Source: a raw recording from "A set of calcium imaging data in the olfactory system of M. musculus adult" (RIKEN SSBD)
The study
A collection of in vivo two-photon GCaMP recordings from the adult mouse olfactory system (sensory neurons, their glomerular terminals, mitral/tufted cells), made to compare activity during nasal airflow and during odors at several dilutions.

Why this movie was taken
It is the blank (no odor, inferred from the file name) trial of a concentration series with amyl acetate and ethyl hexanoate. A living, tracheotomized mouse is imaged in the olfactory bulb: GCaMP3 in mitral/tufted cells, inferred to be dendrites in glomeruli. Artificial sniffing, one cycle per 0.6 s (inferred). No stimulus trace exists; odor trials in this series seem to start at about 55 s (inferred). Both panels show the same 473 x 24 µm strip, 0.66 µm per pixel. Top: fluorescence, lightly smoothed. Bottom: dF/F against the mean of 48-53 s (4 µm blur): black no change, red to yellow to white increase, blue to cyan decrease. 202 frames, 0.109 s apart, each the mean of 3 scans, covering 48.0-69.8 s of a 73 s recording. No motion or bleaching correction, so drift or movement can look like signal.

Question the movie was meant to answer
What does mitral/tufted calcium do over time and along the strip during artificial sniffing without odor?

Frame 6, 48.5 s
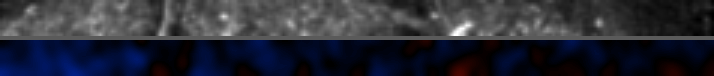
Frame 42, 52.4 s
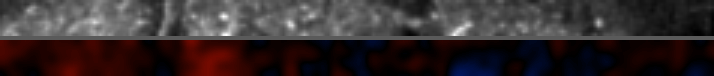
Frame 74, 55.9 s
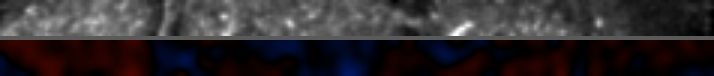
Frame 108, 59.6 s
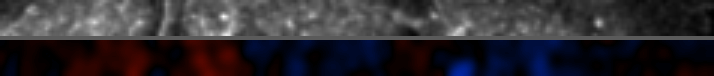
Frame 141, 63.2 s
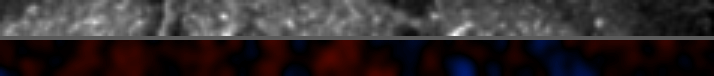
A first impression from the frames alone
A single glomerulus-like territory gives an odor-like calcium response in the blank trial. Mitral/tufted dendrites in the patch go from near baseline at 56.0 s to about 45% above their mean at 56.7 s and stay raised for about 2 s. The edges are sharp and stable, and the bright strand in the gap does not join in. The onset is about 1.5 s after the inferred odor time. The notes report a map along the strip that correlates 0.95 with the amyl acetate 1:8100 trial (0.89 without the patch) at about 40% of its strength. Candidate causes are residual odor in the blank line, a valve or flow-pressure transient acting on an airflow-sensitive glomerulus, a spontaneous external tufted cell burst, or replay of an input pattern after repeated odor trials. The first crest is among the strongest, so a brief pulse that then adapts is possible. If this is contamination, it affects every baseline-corrected dilution curve in the series. If not, it is spontaneous activity that resembles an odor response.

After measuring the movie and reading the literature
Blank trial shows a weak odor-like response
In one trial that should contain no smell, a mouse's olfactory bulb shows a weak pattern resembling its response to very dilute odor, at about the time odor would have been given; the cause, perhaps a trace of odor or a jolt from the air valve, is untested.

What is missing comes first. There is one blank, no valve trace, no trial order and no readable source paper. What follows is one event in one movie; its cause is untested.

The event is there. A glomerulus-sized patch of mitral/tufted dendrites rises to +45% at 56.7 s and averages +30% for about 2 s, while the neighbouring bright strand stays flat. Its 2.1 s mean, 0.28, exceeds every pre-odor window in five trials (0.105 at most).

It is not one glomerulus alone. Five of six territories leave their pre-odor range: patch, left, far end and second strand rise, the middle falls; the right does not change. Some margins are small. Without the patch, the map resembles amyl acetate 1:8100 (r = 0.93), and its strength, 0.31 against 0.13, survives dropping any one territory, three decodings of the display and two other baselines. The null holds only about 15 independent windows. Image shift is about 0.005 pixel. Each frame averages three scans, and the display is smoothed, but neither would create opposite changes in separate territories.

A lone patch burst fits poorly: none of three other humps of the patch in this blank carries the map. In one of five trials, however, slow patch changes before odor do go with the left and far end.

The wide pattern rises at 55.6 s, close to the weak amyl acetate trials (55.8-55.9 s), so delivery-locked input is the best reading. After 58.6 s only the middle and second strand remain outside their range, so the match to the odor window's full length (55.5-62.2 s) rests on two of six territories.

Trace odor and a valve or flow step remain hard to separate. Carry-over is a known hazard: the nearest paper opened attributes after-odor transients to incomplete clearance, and another washed its parts against it. The map's weak relation to sniff amplitude (r = 0.19) and its absence at 55.3-56.2 s with ethyl hexanoate favor odor. Against odor, onset does not lengthen in order of dilution, the wide pattern leads the patch by 0.9 s only in the blank, and the middle is suppressed about as deeply as with real odor, so this is not a scaled copy. An odor-like sniff-phase shift appears in one of six territories.

The 0.95 correlation does not name amyl acetate: ethyl hexanoate gives nearly the same map outside the patch (r = 0.94).

The value is practical: this blank should not be treated as silent. Other blanks with trial order, and a vapor and flow sensor at the nostril, would decide.

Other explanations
1) Valve or flow/pressure step (about 30%). For: rises at the delivery time, before the patch jump; map shared by two odors; middle suppression as deep as with odor; baseline sniff phase relates moderately to the event map (r -0.51). Against: weak match to sniff amplitude (r 0.19 patch-free, -0.16 with patch); sniff amplitude changes modestly (right 0.095 to 0.082, left 0.110 to 0.131); no sign at 55.3-56.2 s in Ehx300, whose valve time may differ.

2) Spontaneous patch burst, alone or on top of a weak wide input (about 15%). For: patch humps of 9-11% elsewhere in the blank; patch jump 0.9 s after the wide rise. Against as a full account: 3 of 3 other humps lack the map; pre-odor patch fluctuations do not consistently recruit left (r 0.17, -0.36, -0.06, -0.20, 0.51) or far end (-0.15, -0.51, -0.30, -0.36, 0.79). In 1 of 5 trials (Ehx300) they do, so a spontaneous coordinated state is not excluded.

3) Replay or expectation-like central pattern (about 4%). No positive evidence.

4) Motion, focus, bleaching, display or averaging (about 1%). Excluded as far as the decoded movie allows.

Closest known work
Nearest, PMC6597857 (passages opened): mitral/tufted two-photon imaging with artificial inhalation. Same: small transients in nominally clean air right after odor, attributed to incomplete clearance of odorant. Differs: follows odor within a trial, whereas here a separate blank has a response at the odor time. What is left as new: one such case, with a strip-wide map.

PMC9352350 (passages opened): parts washed to minimize adsorption and inter-trial contamination; blank and solvent controls. Same hazard; no blank event in the passages read.

PMC3027679 (passages opened): rat, airflow without odor patterns mitral/tufted firing; slow field activity not changed by flow rate. Electrophysiology.

PMC13116878 (passages opened): stable glomerular basal map partly driven by airflow, awake mice; no time-locked blank event in the passages read.

PMC4254087 (passages opened): spontaneous mitral bursts in rat usually over 100 s and asynchronous among neighbours, unlike this event.

PMC3166066 (abstract opening only): receptor-neuron drive of spontaneous mitral/tufted firing.

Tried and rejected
Naming the odor from the 0.95 correlation: rejected (Aa8100 and Ehx300 maps r 0.94). Onset latency growing with dilution: rejected by measured half-rise times. A uniformly scaled copy: rejected, middle suppression nearly full depth. Whole pattern lasting 6-7 s: narrowed to 2 of 6 territories after 58.6 s. Right-territory phase time course against Aa8100: r 0.28, rank 30 of 183 shifts, no better than chance. Projection time course against Aa8100: r 0.77, rank 2 of 183, suggestive only, few independent samples. Correlation coefficient alone: rejected as a test, since patch-free maps reach r 0.7-0.87 before odor. Post-odor stretches of odor trials are not quiet (projection up to 0.33 in Aa2700, 0.43 in Aa100 and higher in Ehx300 after 64 s), so they were not used as null. Display decoding (gamma), choice of panel, baseline, and any single territory: none removes the event.

